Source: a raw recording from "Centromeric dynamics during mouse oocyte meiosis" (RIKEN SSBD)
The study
A collection of confocal time-lapses of mouse oocytes on SUMO, PIAS ligases, Sgo2 and PP2A at centromeres, and on centromeric cohesion.

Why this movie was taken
It is one of several recordings of oocytes expressing dominant-negative PIAS tethered to kinetochores. In this set the linker is, by its name, a cleavable Rec8 fragment (Rec8f); a parallel set uses a non-cleavable one (Rec8f(nc)), so the two can be compared. Left: fluorescence, green is mNeonGreen-PIAS(dn)-Rec8f-CENP-C, magenta is H2B-mCherry (chromosomes). Right: transmitted light, middle plane only. The left panel is a maximum projection of 10 planes 2.6 µm apart, so depth is lost. 145 frames about 5.58 min apart, 0 to 803.2 min; 0.119 µm per pixel, 30 µm field. The stage at the first frame is not recorded, and no treatment time is given. Whole-field jumps are probably microscope re-centring. Images are smoothed, gamma 0.8, with one fixed contrast per channel, so a weak channel may show mostly background; bleaching is uncorrected. Two frames are missing and black. The recording was not chosen for what it shows and may be uneventful.
Question the movie was meant to answer (inferred from the record): in an oocyte carrying the cleavable-linker fusion, how do the chromosomes behave over time, and where and when, if at all, is the green fusion visible?

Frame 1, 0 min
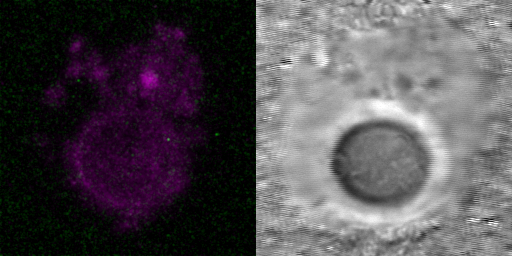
This is a fully grown mouse oocyte still arrested in prophase I, with its germinal vesicle (the large oocyte nucleus) intact. Transmitted light shows smooth nucleoplasm surrounded by granular cytoplasm, and inside it a compact nucleolus about 11 µm across. H2B-mCherry marks chromatin that is still decondensed: it lies diffusely around the nucleolus, brightest along parts of its rim, and extends into patches nearby. The one compact bright focus is probably a heterochromatin cluster. No individual bivalents are resolved.

When such an oocyte resumes meiosis, Cdk1 activation breaks down the nuclear envelope, the bivalents condense and a spindle aligns them. Separase then cleaves Rec8 cohesin along the arms, so homologues separate and a polar body forms, while Sgo2-PP2A protects centromeric Rec8 and keeps sister chromatids paired.

Here CENP-C should bring dominant-negative PIAS to kinetochores, disturbing local SUMO ligase activity. The Rec8 fragment presumably lets separase release PIAS at anaphase I, so its effects before and after that point can be told apart. For now the fusion shows no convincing centromeric pattern: the few mNeonGreen specks are isolated, some lie away from chromatin, and they look like noise. Expression may be low or not yet begun.

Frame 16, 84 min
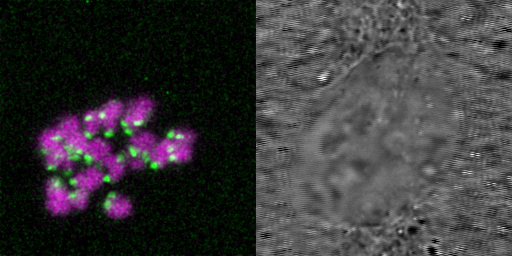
The oocyte has resumed meiosis and is now in prometaphase I. By 28 min the chromatin had drawn into strands while the nucleolus was still intact; at 33 min the nucleolus was smaller but still lay in smooth nucleoplasm, and by 39 min both had dispersed. Germinal vesicle breakdown therefore fell at about 33-39 min. H2B-mCherry then sharpens from a condensed tangle into stubby bodies, many now recognisable as bivalents but not yet aligned, as expected of Cdk1- and condensin-driven compaction.

The fusion now marks centromeres: faint foci at 39 min, obvious by 45 min, have become bright spots, some paired, at chromosome ends. The CENP-C tether therefore works. This rise right at breakdown suggests that breakdown admitted fusion previously kept outside the nucleus, though continuing translation or stronger CENP-C binding could also contribute.

Many foci face the interior of the chromosome group, and a smooth, granule-poor zone surrounds it. In other mouse oocytes, early microtubules draw kinetochores inward and displace organelles; a forming spindle probably does so here, but it is unlabelled.

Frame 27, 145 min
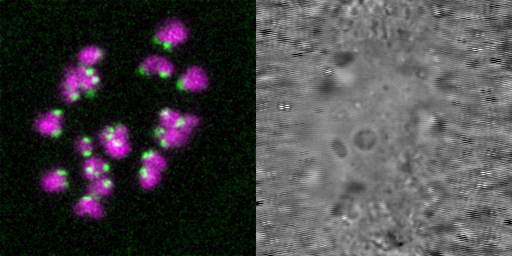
The bivalents have spread out from their crowded cluster, which fits normal early prometaphase I. The spreading was gradual: about half was done by 112 min, and it continued until about 134 min, when the group was widest and its centre nearly empty. By 145 min they were mainly shifting position. Many stand alone, though a few remain touching or overlap in the projection, and no metaphase plate has formed.

The fusion shows the geometry: on almost all well-isolated outer bivalents, the centromeres face the centre while the arms point outward. In other mouse oocytes, a ball of microtubules grows at this stage and chromosomes spread over its surface toward a belt. Probably that is happening here, since the chromosomes surround smooth, organelle-poor cytoplasm, but the spindle is unlabelled.

Both centromere foci often lie on the same side of a bivalent, so most pairs do not look stretched between opposite poles. One small bivalent has foci at opposite ends, possibly early tension or just its orientation. The foci remain clear, so this cleavable fusion shows no sign of release, as expected before separase activation.

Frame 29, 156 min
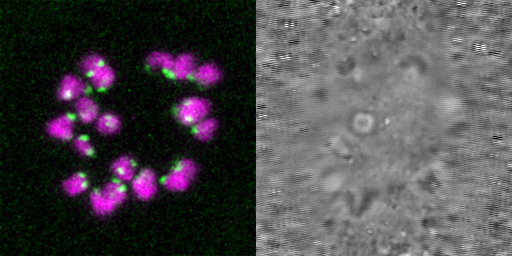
The bivalents have rearranged from an elongated group into a rounder, more complete ring within about 11 min, consistent with an oocyte moving toward the prometaphase belt. Those along the lower and right sides cleared the middle at 151 and 156 min while the far ends of the group drew in, so the ring rounded up and its centre emptied without growing overall. One bivalent still lies inside the ring on the left.

A shell of chromosomes around a ball of microtubules should project some bivalents over the middle. The emptying centre therefore favours a belt, probably viewed close to the axis of the unlabelled spindle, although rotation of the whole group could contribute. In other mouse oocytes, chromosomes congress along the surface of the spherical spindle into this belt before spindle elongation stretches them toward the poles (PMC12457643).

Many centromeres marked by the fusion still face inward. The small bivalent keeps its foci at opposite ends, but if the axis runs in depth, its lateral orientation would not mean pole-to-pole tension, which weakens my earlier suggestion. Homologues remain joined and the foci persist, so nothing indicates fusion release.

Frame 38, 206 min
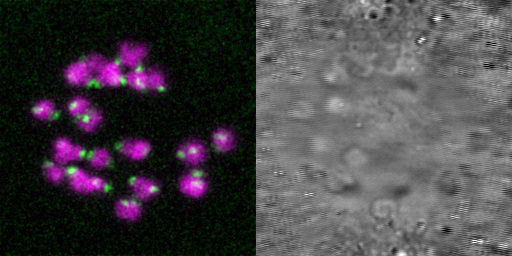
The oocyte is still in prometaphase I, and its belt-like arrangement has now broken up rather than tightening into a metaphase plate. The bivalents kept an open ring until about 178 min. From 190 min some moved inward from the lower side, and by 206 min they lie in an upper cluster, a looser lower group and a few outliers, with a gap at the upper right.

The unlabelled microtubule ball may be elongating into a bipolar spindle, as other mouse oocytes do a few hours after breakdown, with kinetochores being pulled into new positions. The chromosome group could also be tilting, which would bring bivalents over the centre in projection. Either way, my end-on belt no longer describes the arrangement.

Several bivalents now show fusion-marked centromeres on opposite sides, including one near the centre at 201 min. This hints at attachments toward opposite poles, but others still have both foci on one side, so biorientation is at best partial. Homologues show no clear separation and the foci persist, giving no sign of separase activation.

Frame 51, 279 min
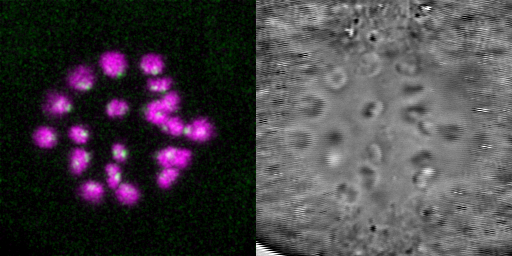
The bivalents have regrouped into a compact rosette, most likely a belt or forming metaphase I plate seen close to its spindle axis. Until about 229 min they were scattered, several stretched in roughly similar directions with fusion-marked centromeres at opposite ends, which suggests bipolar pulling partly across the view. The outliers had mostly rejoined by 245 min, and by 268 min a ring surrounded a few inner bivalents, most of which look rounder with centromeres over or just inside the chromatin. Many bivalents now appear together in the single transmitted-light plane, supporting a flat arrangement. The unlabelled spindle has probably tilted, so the earlier loss of the ring may have been partly tilt rather than true break-up.

The oocyte margin has also come closer, perhaps early spindle migration, or a change in cell orientation.

About 20 bodies remain, matching intact bivalents. The fusion foci look fainter, but bleaching, depth or overlap could explain this; without homologue separation, it does not show separase release.

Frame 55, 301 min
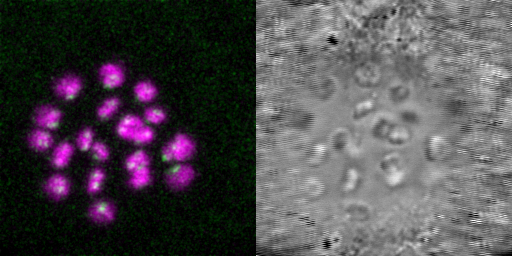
The oocyte keeps its bivalents in the rosette for another 22 min, still before anaphase I, but the ring is filling in. Outer bivalents away from the crowded side hold their places, while others have moved inward, so the chromatin near the centre has about doubled. Two small inner bivalents have drawn together, and those in the crowded right-hand group have exchanged neighbours. A change from belt toward plate would look like this; the unlabelled spindle is probably still adjusting attachments and positions rather than holding a settled plate.

Most outer bivalents are rounded, with fusion-marked centromeres on the side facing the middle. Seen near the spindle axis, a bioriented bivalent could look like this, with its two centromeres stacked in depth and its arms pointing outward, but the projection cannot prove it. Several inner bivalents now look elongated, some with foci toward opposite ends, suggesting partial tilt or tension across the view.

By 296 and 301 min some foci project inward from right-hand bivalents, perhaps where kinetochore microtubules pull. Roughly 20 bodies remain and foci persist, so there is no sign of homologue separation or fusion release. The nearby oocyte margin shifts with the field, weakening my suggestion of spindle migration.

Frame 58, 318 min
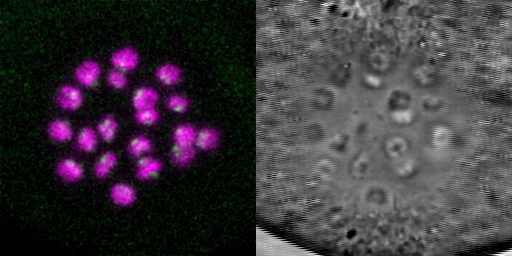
The oocyte is still in late prometaphase or early metaphase I, and its bivalents keep shifting within the rosette without homologue separation. Two small inner bivalents moved end to end by 312 min and appear as one body at 318 min. Probably one now lies above the other, since fusion of chromosomes would be unexpected. Nearby, the lower inner pair separated, while the touching pair above it turned. At the right, two overlapping bivalents resolved at 312 min, one moving to the outside, making about 20 bodies countable, as expected for the full mouse complement.

More bivalents now look round, with centromeres over their chromatin rather than on the side facing the middle. Several also appear as rings in transmitted light. Both fit bivalents turning toward an end-on view, as the unlabelled spindle tilts or pulls homologous kinetochores toward poles separated in depth, but depth is not resolved.

The fusion remains at centromeres as faint foci, so separase-dependent release is not evident.

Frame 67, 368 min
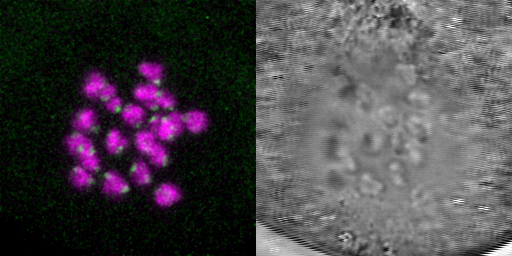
The oocyte is still before anaphase I, but its bivalents have left the open rosette, probably because the unlabelled spindle is tilting and swivelling while kinetochores keep pulling. The rosette changed little until 335 min, then by 346 min the bivalents crowded together. At 346 and 351 min several were elongated in roughly the same direction, with fusion-marked centromeres at opposite ends. This is the best evidence so far that some bivalents are bioriented and under tension, their shared axis having swung partly into view.

That alignment did not last. Many bivalents looked rounder and better separated at 357 min, and by 368 min they form a smaller, more overlapping group with fewer sharply outlined in the transmitted-light plane. Tilt explains this well, though individual bivalents also changed neighbours, so some congression or reorientation is likely.

Several foci stand out again at chromosome edges, so their earlier faintness partly reflected overlap with chromatin. With no coordinated homologue separation, separase-dependent release is not evident.

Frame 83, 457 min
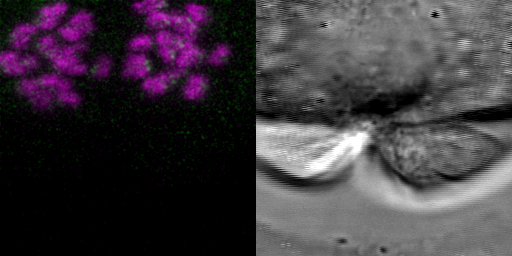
The oocyte has entered anaphase I between 452 and 457 min: two chromosome groups of roughly similar size, cut off by the frame edge, now lie about 15 µm apart, so homologues have almost certainly separated. One dim body between them may be lagging or simply lie at another depth.

Before this, the scattered bivalents drew together. By 413-441 min many were elongated in roughly the same direction, with fusion-marked centromeres at opposite ends, and smooth cytoplasm flanked the chromosomes in transmitted light. At 452 min they still formed one group of strongly parallel bodies. This fits a bipolar spindle lying largely across the view, and the groups separated along roughly that axis.

Separase activation is therefore likely, as is arm Rec8 cleavage. Fusion foci lose about half their contrast by 457 min, but faint ones can still be picked out in both groups. This fits partial linker cleavage, but H2B-mCherry is dimmer too, by about a quarter, so a changed imaging position could contribute.

A cortical indentation lies in line with the gap, possibly a furrow. The granular body outside it shows no chromatin, so it is not demonstrably a polar body.

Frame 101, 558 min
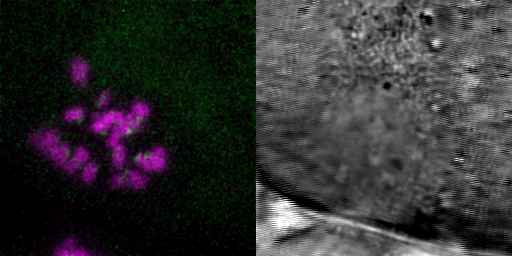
The oocyte has completed homologue separation and moved towards meiosis II. By 474 min its tracked chromosomes had packed into a dense mass, and at 491-508 min this was a compact cap about 9 µm long and 5-6 µm thick. They began to loosen at 524 min and spread into separate condensed bodies by 541-558 min. This fits late anaphase or telophase I followed by prometaphase II, without visible nuclear re-formation. A second chromatin mass at 558 min, just beyond the oocyte margin, is probably the polar body's set.

Fusion foci were weakest at about 480-496 min and clearer at 502-535 min, so release was not complete. They stayed at roughly half their contrast before anaphase even though H2B-mCherry had recovered its brightness in the cap. Partial cleavage of the linker fits this, although packing also blurs neighbouring foci; some linker may have escaped separase, or newly made fusion may have loaded afterwards. At 508 min the foci lie mainly on the edge away from the cortex, as expected if centromeres led poleward.

The bodies reach about 22 µm across at 547 min, then about 17 µm at 558 min, with no plate. The unlabelled meiosis II spindle may still be assembling or be viewed obliquely; whether any sister chromatids have separated early cannot be judged.

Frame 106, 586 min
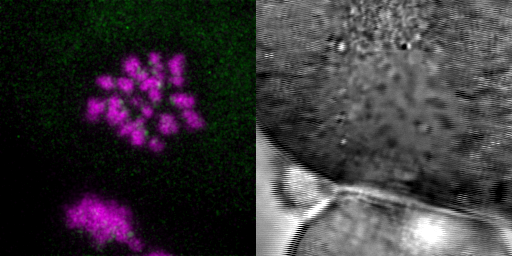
The oocyte is now in prometaphase II, its chromosomes having gathered from an irregular scatter into a rosette. By 563-569 min they bordered a loose ring around a sparse centre; by 580 min they had closed into a group about 14 by 12 µm, which holds its shape at 586 min. Many small dark bodies now share the transmitted-light plane within smooth cytoplasm at matching positions, so this is probably a fairly flat belt or forming plate seen near the axis of the unlabelled spindle. Tilt could account for part of the tightening.

About 20 bodies can be distinguished, as expected for paired sister chromatids. This argues against wholesale early sister separation, though a few single chromatids could be hidden. Faint fusion foci persist at chromosome edges, many facing inward.

The second chromatin mass lies within a separately bounded cell beside the oocyte, supporting its identity as the polar body's set. It stays a hazy mass without resolved chromosomes, unlike the oocyte's set.

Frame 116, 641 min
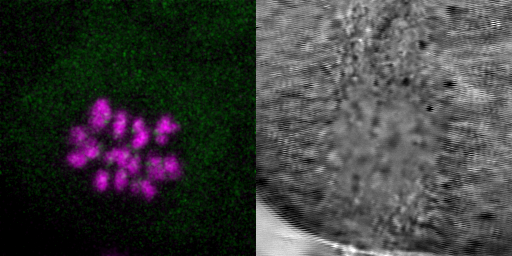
The oocyte remains in meiosis II, probably late prometaphase or early metaphase, holding most chromosomes together while their places within the group still change. The group keeps nearly the same overall size, but neighbours regroup: it flattens somewhat around 614-625 min, then by 630-641 min many bodies stand farther apart around open spaces. Kinetochores on the unlabelled spindle are probably still adjusting attachments, with spindle tilt or rotation adding to the changes. The smooth cytoplasm around the group supports a persistent spindle.

One small body leaves the group on the cortical side: it is detached at 608 min and lies dimmer and farther out at 614 min, but is not separate at 619 min. At 608 min it carries about half the H2B signal of an average chromosome in the group, so it could be a small chromosome that aligned late and rejoined, or a single chromatid.

The polar body's chromatin shows a distinct lobe at 602-608 min, so that set is less uniform than I described. In the oocyte, weak fusion foci persist at chromosome edges. No coordinated sister separation is visible.

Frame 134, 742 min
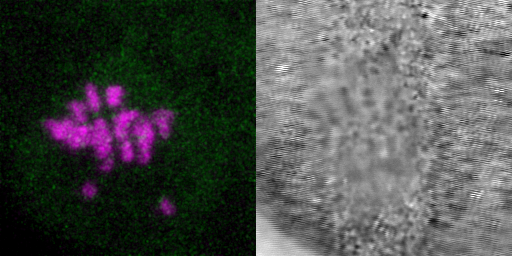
The oocyte is still in meiosis II without a stable metaphase plate, and several small chromatin bodies have strayed from the main group. A tail of them projects at 658 min, one stays detached from 664 to 686 min, two lie apart at 692 min and about four at 697 min. Nearly all lie on the cortical side, inside the oocyte and so distinct from the polar body's set; a faint one appears on the inner side only at 714 min.

Most single strays carry roughly 0.3-0.5 of the H2B signal of an average chromosome in the group, which supports single chromatids freed by early loss of centromeric cohesion. Two touching bodies at 697 min appear as one at 703-720 min, then as two again at 725 min and about 4 µm apart at 731 min, each with about half the joint signal. Sisters coming apart would look like this, though two chromatids meeting by chance, or small whole chromosomes out of focus, cannot be excluded. Two strays lie about 9 µm apart at 742 min.

From 708 min the rosette becomes a broader, crowded band with many bodies elongated roughly across it. The smooth zone also lengthens, so the unlabelled spindle has probably tilted into view, placing most strays towards one pole. Repeated straying argues against stable metaphase II arrest. The fusion foci are barely discernible now, but bleaching or overlap could explain that, and there is no coordinated anaphase II.

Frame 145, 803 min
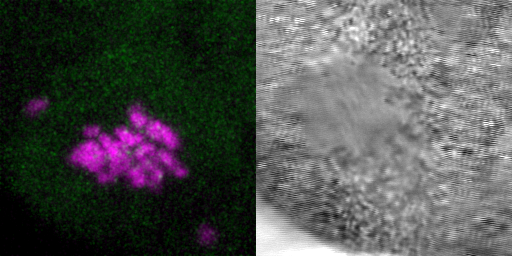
The oocyte ends the recording still in meiosis II without a stable metaphase plate, and small chromatin bodies now stray on both sides of the main group. At 747 min one lies on the inner side and two on the cortical side. A body is seen on the inner side in each frame to 781 min, whereas the cortical ones come and go: none is detached at 759-764 min, one at 770 min and two at 775-781 min. By 803 min two dim strays sit about 25 µm apart, flanking the group, so straying is no longer mainly towards one pole.

Some strays probably rejoin or move in depth. Most carry about 0.3-0.6 of an average chromosome's H2B signal, and single chromatids lacking a sister to balance pulling could drift to either pole, which strengthens early cohesion loss; small uncongressed chromosomes remain possible. Fine striations in the smooth zone from about 770 min probably reflect spindle fibres.

Most chromosomes stay together, so this is not coordinated anaphase II. A few faint fusion foci remain on them, so release was apparently incomplete or followed by reloading. Whether tethered PIAS(dn) causes the straying cannot be judged from this oocyte alone.

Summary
The mouse oocyte resumed meiosis and broke down its germinal vesicle at about 33-39 min. Chromatin condensed into about 20 bivalents, and PIAS(dn), tethered through CENP-C, appeared at their centromeres. The bivalents spread into a ring by about 156 min, lost it by 206 min, and regrouped as a rosette by 279 min that then filled in and kept shifting. The unlabelled spindle probably drove these movements, with tilt adding to them. By 413-441 min many bivalents were stretched along a shared axis. Homologues separated between 452 and 457 min, so separase had very likely cleaved arm Rec8. Chromosomes packed into a compact cap at 491-508 min, then spread again by 541-558 min, with no visible nuclear re-formation. Beside the oocyte lay a separate chromatin mass, probably the polar body's set. A meiosis II rosette of about 20 bodies formed by 586 min, but no stable plate followed. One small body strayed briefly at 608-614 min, others repeatedly from about 658 min, and two flanked the main group at 803 min.

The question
The movie answers this partly. Chromosome behaviour is clear: bivalents condense, form rings and rosettes, complete anaphase I (452-457 min), and enter meiosis II without stable alignment. The fusion has no convincing pattern at 0 min, forms faint centromeric foci at 39 min, and is bright at about 50-250 min. Its focus contrast then halves before anaphase. Two oocytes with the non-cleavable linker show a similar decline, so bleaching, geometry or turnover, not linker cleavage, best explains it. Contrast halves again at anaphase and stays low in the cap (about 0.5-0.6 of the level just before), although H2B-mCherry recovers. Two sibling cleavable oocytes give about 0.4-0.5, the two non-cleavable ones 0.7-1.4. This supports partial release at anaphase I, but few oocytes, crowding and a measure close to noise leave it unproven. Faint foci remain to 803 min, so release was incomplete or followed by reloading.

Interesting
First, small, dim bodies stray in meiosis II, on opposite sides at 803 min. Most carry about 0.3-0.6 of an average chromosome's H2B signal, and one doublet divides into two halves at 725-731 min. They are probably single chromatids freed by early loss of centromeric cohesion, though small uncongressed chromosomes remain possible. Elsewhere, PIAS and SUMO are reported to be needed to keep pericentromeric cohesin after anaphase I (PMC12436617), so residual PIAS(dn) could contribute. But similar strays appear in one of the two non-cleavable oocytes and rarely in the other, so linker type alone does not explain them. Chromosome spreads with centromere counts would decide.

Second, a diffuse mNeonGreen haze rises in the cytoplasm, from about 370 min and more strongly after 620 min. It also rises in both non-cleavable oocytes, so it does not report cleaved PIAS(dn); newly translated fusion, autofluorescence or position effects are likelier. Uninjected oocytes would separate these.

Third, bivalents kept changing neighbours for hours before anaphase I, suggesting slow attachment stabilisation, perhaps from disturbed SUMO ligation. Spindle tilt and normal variability make this uncertain. Tubulin labelling, cold-stable microtubule assays and oocytes with tethered inactive control protein would help.

